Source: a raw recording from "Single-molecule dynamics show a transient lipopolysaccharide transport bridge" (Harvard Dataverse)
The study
The authors image bacteria (inferred to be live Escherichia coli) with one dye-labelled Lpt subunit (LptA, B, C, D or E). These proteins carry LPS from the inner to the outer membrane. Some recordings track spots; others, with slower frames, measure spot lifetimes. The collection also compares altered or extra LptC, an LptC-LptA fusion and LpxC inhibition with controls.

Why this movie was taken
It is one of several recordings of labelled LptB (grey), the cytoplasmic ATPase of the inner-membrane complex, in cells carrying an arabinose-inducible LptC-LptA fusion. This is the uninduced control, without arabinose; others are induced. The LptB label is inferred from strain numbers; tag and dye are unknown. TIRF lights only the cell side next to the coverslip; cell outlines are not shown. No stimulus is recorded. 150 frames, 0.50 s apart (0 to 74.8 s), begin a 200 s recording. The spot-rich crop is 30.7 µm wide, 0.080 µm per pixel after 2x enlargement, lightly smoothed, background-subtracted, at fixed contrast, without bleach or drift correction. Spots can vanish by bleaching, blinking or leaving the lit zone; some may be dye on the glass. Brightness and spot counts are not comparable between movies.

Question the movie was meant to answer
How long do individual LptB spots stay visible, and do they move, when the fusion is not induced?

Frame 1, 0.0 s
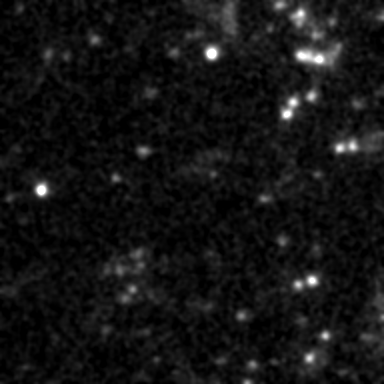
LptB is the cytoplasmic ATPase of the LPS exporter. In work on the purified machine, two LptB copies sit beneath LptF and LptG, and their ATP cycles lift LPS out of the inner membrane and push it through LptC, then along an LptA bridge to LptD-LptE in the outer membrane. A complex joined to that bridge should be held nearly still by the outer membrane, whereas an unbridged one should wander in the inner membrane and blur within a slow frame. Spot movement and lifetime therefore probe bridging indirectly, here without the LptC-LptA fusion induced.

At this first moment, some LptB is localized enough to form compact, diffraction-sized spots. Several come in pairs about 1 µm apart, close enough to share one cell, though without outlines I cannot assign them. Faint rod-like haze beside two of the brightest groups probably marks cell bodies, and could be mobile or out-of-focus LptB or autofluorescence. Weak clustered spots elsewhere suggest dimmer or briefly resident molecules. The two brightest isolated spots could be several LptB molecules together or dye on glass. One frame cannot show whether any spot is bridged, and later disappearance could be bleaching as easily as bridge release.

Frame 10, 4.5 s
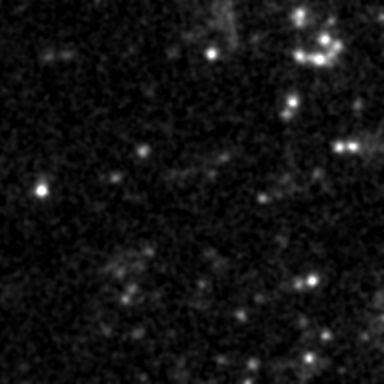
Most LptB that was in compact spots stays put: the close pairs keep their positions to within roughly 0.1 µm over 4.5 s. A freely diffusing inner-membrane complex would typically wander several tenths of a micrometre in that time. Such confinement is what a bridge to the outer membrane would produce without the fusion induced, but LptB stuck to the glass would look the same.

Turnover is patchy. One spot beside a stationary pair holds steady through 3.0 s and is gone by 4.0 s without visibly drifting away; the lower member of that pair then dims sharply by 4.5 s. Abrupt loss in place fits bleaching or blinking of one or a few dyes, or release into motion too fast to resolve. Conversely, a bright spot has formed by 3.0 s above the curved cluster and persists, probably mobile LptB becoming held or a dye recovering from a dark state. The upper bright isolated spot weakens without vanishing, which favours several dyes there.

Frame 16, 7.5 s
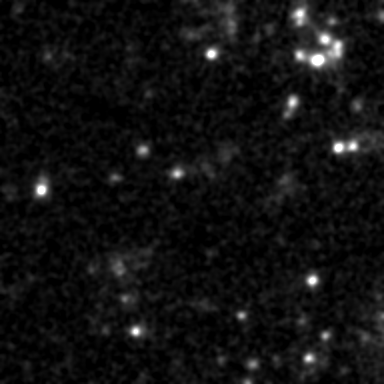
LptB is still being captured into held positions while other spots are lost, so the stationary population turns over within a few seconds. One spot forms at the end of a faint rod-like haze, probably a cell about 5 µm long: it is weak at 5.5 s, bright by 6.5 s and then stays put. Arising within that haze, it is more likely LptB in a cell than dye on glass; probably mobile LptB was held there, perhaps by a complex completing its bridge, though dark-state recovery or movement into the lit zone would look similar. A second spot, lower left, brightens within one frame at 5.0 s and also stays.

Residence varies widely. The weaker member of the lower-right pair vanishes in one frame at 5.0 s while its neighbour persists; a dim spot near mid-field lasts until 7.0 s; another near the bottom shows for about a second around 6.0 s. These losses show no tracked escape, so bleaching and release remain indistinguishable. The other close pairs barely move over 7.5 s.

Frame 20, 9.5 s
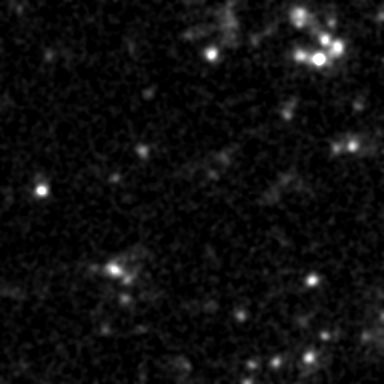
LptB that was captured a few seconds ago is now lost, which gives individual residence times. The spot at the end of the long haze, bright from 6.5 s, dims at 8.0 s, smears about 0.3 µm into the probable cell and is gone by 8.5 s, while the haze persists. The smear could be a complex released back into inner-membrane diffusion, but the haze dims rather than brightens as the spot goes, so bleaching or loss from the lit zone fits as well. The lower-left spot that arose at 5.0 s fades in place at 9.0 s and is gone by 9.5 s, after roughly 4 s.

Two pairs each lose most of one member. The upper member of the pair below the cluster drops in place at 9.0 s. The left member of the right-hand pair falls over 8.0 to 8.5 s and leaves a weak remainder centred about 0.2 µm away. That is too far for the second LptB of the same complex, so a separate, dimmer molecule probably sat beside it. New capture continues: LptB appears within one frame at 8.0 s in the lower-left haze and stays. The bright isolated spots hold for the full 9.5 s, so lifetimes are broad.

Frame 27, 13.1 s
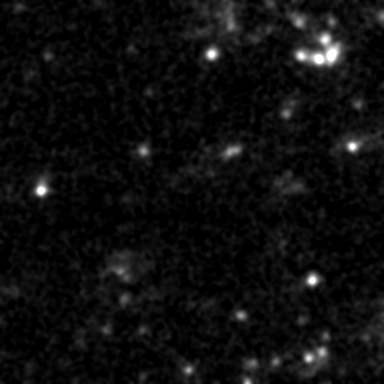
LptB keeps exchanging between held and diffuse states, and one of the clearer captures has just ended. The bright spot in the lower-left haze, probably the one that arose at 8.0 s, holds through 11.0 s and is gone by 11.5 s, while the haze remains. It was therefore visible for about 3 s, ended by bleaching or release.

At the end of the mid-field haze opposite the site used at 6.5 to 7.5 s, LptB becomes bright at 10.0 s but alternates between compact and smeared, and by 13.1 s is drawn out along the haze. This suggests loose confinement in a cell rather than firm bridging or dye fixed on glass. Below the cluster, the third spot, lost by 4.0 s, is back at the same place to within 0.05 µm at 10.5 to 11.0 s and gone again by 12.0 s. So exact a return favours blinking of one fixed dye, or repeated use of one anchor. Beside the lowest bright spot at lower right, LptB first forms a streak at 12.0 s, then resolves into a second spot about 1 µm away. Near the bottom another spot is newly fixed from 11.0 s.

The weak remainder in the right-hand pair vanishes at 13.1 s, the loss of a second, dimmer molecule. The bright isolated spots persist in place beyond 13 s.

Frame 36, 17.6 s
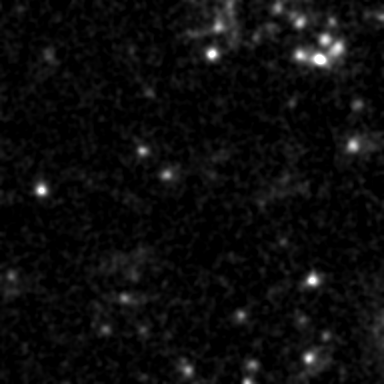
LptB is now being held at the opposite end of the mid-field haze, about 0.7 µm from where it sat at 6.5 to 7.5 s, so localization there is not tied to one site. At 14.1 s a compact spot sits at the recent end and a weak one about 6 µm away at the other. By 14.6 s both have dissolved into faint haze, and from 16.6 s LptB is compact again only at the far end. This is probably mobile LptB in one cell, briefly held near each pole, but the two spots coexisted, so they need not be one molecule travelling.

Beside the lowest bright spot at lower right, the second spot fades into haze by 14.6 s, returns at the same place by 16.1 s and is lost again at 17.6 s. Blinking or repeated capture at one site would both do this, so visible time can underestimate binding time. In the curved cluster, the rightmost LptB spreads into an arc, then re-forms about 0.8 µm away. The bright isolated spots remain fixed.

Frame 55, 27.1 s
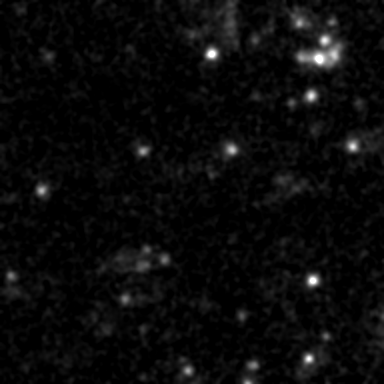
LptB in the probable mid-field cell is held only in brief bursts that alternate between its ends. At the far end it fades after 17.6 s and is last seen at 19.1 s. The original end then lights at 19.6 to 20.1 s, both ends hold a spot at 22.1 to 22.6 s, and by 24.1 s only haze remains. The original end is compact again at 24.6 to 25.6 s, blurred at 26.1 to 26.6 s, and compact once more at 27.1 s. Visits of about 1 s fit repeated short capture, perhaps by incomplete bridging, or one confined complex moving in and out of focus; these need not be the same molecules.

The lower-left haze behaves similarly: two spots at 22.1 s dissolve by 24.1 s, and three small ones are present at 27.1 s, one close to an earlier site. In the curved cluster, the left member, fixed since the start, is lost over 19.6 to 20.1 s and only partly re-forms, while the central spot stays fixed.

Below the cluster, a spot appears at 26.1 s without visible approach, for the third time at the same place to within 0.05 µm. Such precision favours blinking of a fixed dye or one reused anchor over random capture. The left isolated spot dims in place by 25.6 s, consistent with bleaching of some of several dyes.

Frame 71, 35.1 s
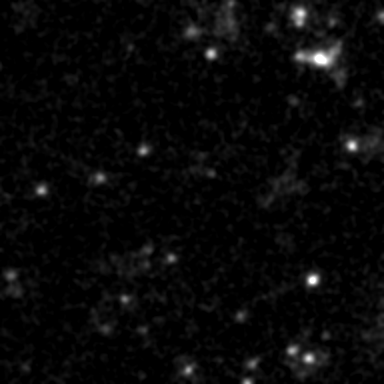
One of the clearest complete residences now ends. LptB held above the curved cluster, which arrived abruptly at 3.0 s, fades at 27.6 s and is gone by 28.1 s, after about 24.5 s at one place. It shows that LptB can stay fixed for tens of seconds and still be lost, though bleaching would end it the same way.

The end spot in the probable mid-field cell is already gone at 27.6 s, leaving weak, flickering signal there and diffuse haze from 32.6 s. The cell's total signal halves as the spot goes, back to its level before that visit, and the haze gains nothing, so this loss does not favour renewed mobility over bleaching or exit from the lit zone.

In the curved cluster, the central LptB stays put while its right side alternates between arc and compact spot, so held and mobile LptB probably coexist there. The bright spot below falls to a weak remainder at 27.6 s, after about 1.5 s. Another appears nearby only around 31.1 s.

LptB also appears for one frame, at 33.6 s, beside the right-hand spot, on the side where its partner was lost. A left-side spot arises at 33.1 to 33.6 s and remains, and one beside the lowest lower-right spot is new at 35.1 s. Capture and dye recovery remain equally possible for these arrivals.

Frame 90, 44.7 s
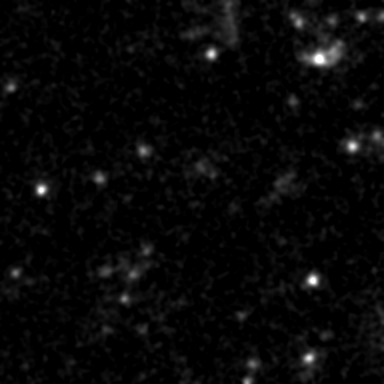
LptB is seen moving as a resolved spot. The one beside the lowest lower-right spot advances stepwise, by up to about 0.5 µm per frame, from 35.1 to 36.6 s, covers about 1 µm, slows near a new position until 37.7 s and is lost by 38.7 s. So slow and continuous a track suggests a confined or intermittently held inner-membrane complex rather than one firmly bridged.

In the probable mid-field cell, a compact spot forms at one end of the haze at 38.2 s, dims at 39.7 s, is back at 40.2 s and is gone by 40.7 s, a visit of about 2.5 s. Similarly, LptB flickers 1.4 µm to one side of the right-hand spot from 38.2 s and is lost by 41.2 s, while another, about 2 µm away on the other side, is compact from 39.2 s and stays to 44.7 s. Short and longer residence thus occur close together, possibly in one cell.

Near the bottom, a spot fixed since 11.0 s vanishes within one frame after 39.2 s, ending a 28 s residence. One abrupt step without haze is what bleaching of a single dye would give.

The left isolated spot brightens in place by 38.2 s, so its earlier dimming was not simply permanent bleaching; blinking or rebinding is more likely. The cluster's central LptB remains fixed while its flanks keep shifting.

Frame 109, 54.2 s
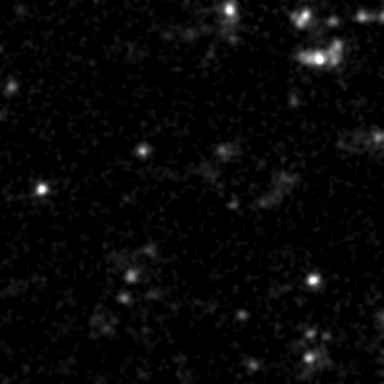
Long-held LptB is now being lost too, so stable localization has an end even where it outlasted many brief captures. The right-hand spot, fixed since the start, keeps its place through 51.7 s and is gone by 52.7 s. The haze along the probable cell does not brighten as it goes, so released LptB is not visible there; bleaching or loss from the lit zone fits at least as well, and merely unmasks haze already present. The upper isolated spot holds through 53.2 s and is absent at 53.7 s with no visible escape. The left-side spot that arose at 33.6 s also disappears after 51.7 s, a visit of about 18 s.

Arrivals continue. Within the rod-like haze at the top, LptB becomes bright and compact within one frame at 52.2 s and stays there to 54.2 s, probably a complex being held. Above the cluster, another bright spot forms over 52.2 to 53.2 s beside a dimmer one and also stays. A third appears at 49.7 s about 2 µm above the lowest lower-right spot and persists. In the mid-field cell, LptB is compact for single frames at 47.7 and 52.2 s, at different places along the haze, consistent with very brief holding. The cluster's center and two other bright spots remain fixed.

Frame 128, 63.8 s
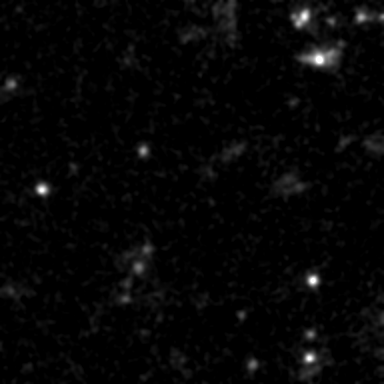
LptB in the rod-like haze at the top has completed a longer visit: the compact spot that formed at 52.2 s stays at one site through 62.8 s and is gone at 63.8 s, so it was held for roughly 10.5 s, against the 3 to 5 s of several earlier captures. Haze still fills the same rod but is no brighter than before the spot arrived, so the loss is not visibly a release into the inner-membrane pool; bleaching or exit from the lit zone would look the same. Two short-lived spots lie 3 to 4 µm away, one bright for a single frame at 55.7 s and one visible from 56.7 to 57.7 s, consistent with brief holding.

At the far end of the right-edge haze, the spot present since 39.2 s is lost after 54.2 s, a visit of about 15 s, and only diffuse signal remains.

In the curved cluster, LptB on the right flank moves from arc to a compact spot beside the center at 59.2 s, shifts upward by 60.7 s, then fades, while the center never moves. Thus mobile and fixed LptB still coexist. The spot 2 µm above the lowest lower-right one has now lasted about 14 s. The bright isolated spots at left and lower right remain fixed, so dye on glass is not excluded.

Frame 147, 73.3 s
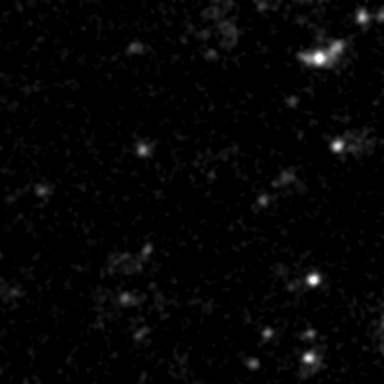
LptB in the right-edge cell becomes held, the clearest capture of this interval. At the inner end of the haze a weak spot at 65.3 s is bright by 65.8 s and stays at one site to 73.3 s, at least 7.5 s. Its adjacent haze is not depleted, so the spot adds to the diffuse signal instead of visibly drawing it in. One or a few complexes are probably held, perhaps by bridging, while others in that cell keep diffusing; dye recovery in place is the alternative.

In the top rod, LptB is held again from 66.8 to 69.8 s, about 1.1 µm from its previous site, then only haze remains. At one end of a mid-field haze it is compact at 70.3 s, absent at 71.8 s and back at the same place at 73.3 s, so recapture or blinking again shortens apparent lifetimes.

The bright pair above the cluster, held side by side since about 52.7 s, loses both members in the same frame at 66.3 s. Independent bleaching would rarely do that, so the two probably left the lit zone or detached together. The left isolated spot falls to a weak remainder by 70.8 s, in place, fitting loss or blinking of several dyes. LptB above the lowest lower-right spot has now lasted about 24 s. Without fusion induction, visible residence thus spans seconds to tens of seconds, with bleaching uncorrected.

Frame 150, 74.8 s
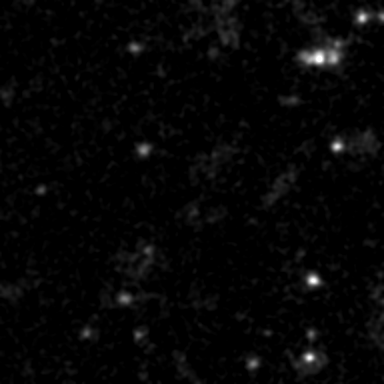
LptB is still leaving and entering held states at the 0.5 s frame time. In the probable cell below the right-edge spot, LptB compact at one end at 73.3 s is gone by 73.8 s, leaving weak haze along a rod about 3 µm long that was there before. Release into the inner membrane is possible, but bleaching, blinking or exit from the lit zone would leave the same pool visible. Near the bottom, another spot fades in place over about a second, with no spreading to favour release.

At lower left, LptB is faint at 73.8 s and compact at one site by 74.3 s, a capture or dye recovery. The cluster's right flank blurs into a streak, then is compact about 0.9 µm away beside the unmoved center. The right-edge spot has now held for at least 9 s while its neighbouring haze shifts.

Uninduced cells thus probably contain mobile LptB alongside LptB held for seconds to tens of seconds. This is compatible with transient bridging, but without bleaching and glass controls it gives no bridge lifetime.

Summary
LptB is the cytoplasmic ATPase that powers LPS export. In other work, its inner-membrane complex (LptB2FG with LptC) pushes LPS along an LptA bridge to LptD-LptE in the outer membrane. A bridged complex should be nearly still, whereas an unbridged one should diffuse and blur; an inner-membrane protein (TolA) does slow down when a colicin links it to the outer membrane [PMC5852019]. In this uninduced control, LptB shows both behaviours throughout. Diffuse haze, probably mobile LptB in cell bodies, persists in several rods while compact spots form within it and are lost. In the mid-field cell, the held site switched ends: one end at 6.5 to 7.5 s, the other at 10.0 to 14.1 s, near the first again at 16.6 to 17.6 s, and the second in bursts at 24.6 to 27.1 s. The top rod held LptB from 52.2 to 62.8 s. In the right-edge cell a spot formed at 65.3 to 65.8 s and was still fixed at 74.8 s. Long-held spots were also lost, as at 28, 39 and 52 to 54 s. In the losses checked, the surrounding haze did not brighten, so release into a mobile pool was not seen directly. Over the movie the haze in several cells fades to about half or less. The pattern fits intermittent bridging, which the movie cannot show directly.

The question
Partly answered. Outside the crowded cluster, 56 bright visits began and ended on camera: about 40% lasted 1.5 s or less, about 85% lasted 5 s or less, and four exceeded 15 s. Longer complete examples are 10.5 s (52.2 to 62.8 s), 15 s (39.2 to 54.2 s), 18 s (33.6 to 51.7 s), 24.5 s (3.0 to 27.6 s) and 28 s (11.0 to 39.2 s). One spot present at the start lasted to 51.7 s, and a few sites, including the cluster's center and two at lower right, hold signal for all 74.8 s, so those durations are lower limits. Most compact spots hardly move while visible: net shift is typically about 0.1 µm, though linking favours still spots. Motion appears as haze, smears, cluster-flank shifts of 0.7 to 1 µm, and one resolved spot that travels about 1.1 µm in steps (35.1 to 37.7 s). Bleaching, blinking, multiple dyes per spot and dye on glass are unresolved, so these are not binding lifetimes. Whether the fusion changes them needs the induced recordings.

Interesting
1. Some sites are reused. Below the cluster, LptB is visible at 0.0 to 3.5 s, 10.5 to 11.5 s and 26.1 to 27.1 s within about 0.05 µm, which blinking of one fixed dye would explain best. The right-edge spot at 74.8 s instead lies about 0.2 µm from spots lost by 13.1 s, so it may be a different complex at a nearby anchor, such as stable LptD-LptE. Confident of the reuse, unsure of the cause. Test: two-color imaging with LptD, and blinking controls in fixed cells.

2. Held LptB often sits at the ends of haze (27.1 and 74.8 s), perhaps marking polar bridging sites. Low confidence: no outlines, few cells, and TIRF favours some surfaces. Test: membrane stain and mapping over many cells.

3. The lowest bright spot at lower right stays fixed for 74.8 s inside persistent haze, so fixed and mobile LptB may share one cell. This could be a long-lived bridge or an aggregate, though dye on glass beneath a cell is possible. Moderate to low confidence. Test: unlabelled cells, bleaching-step counts and LptA or LptD depletion.

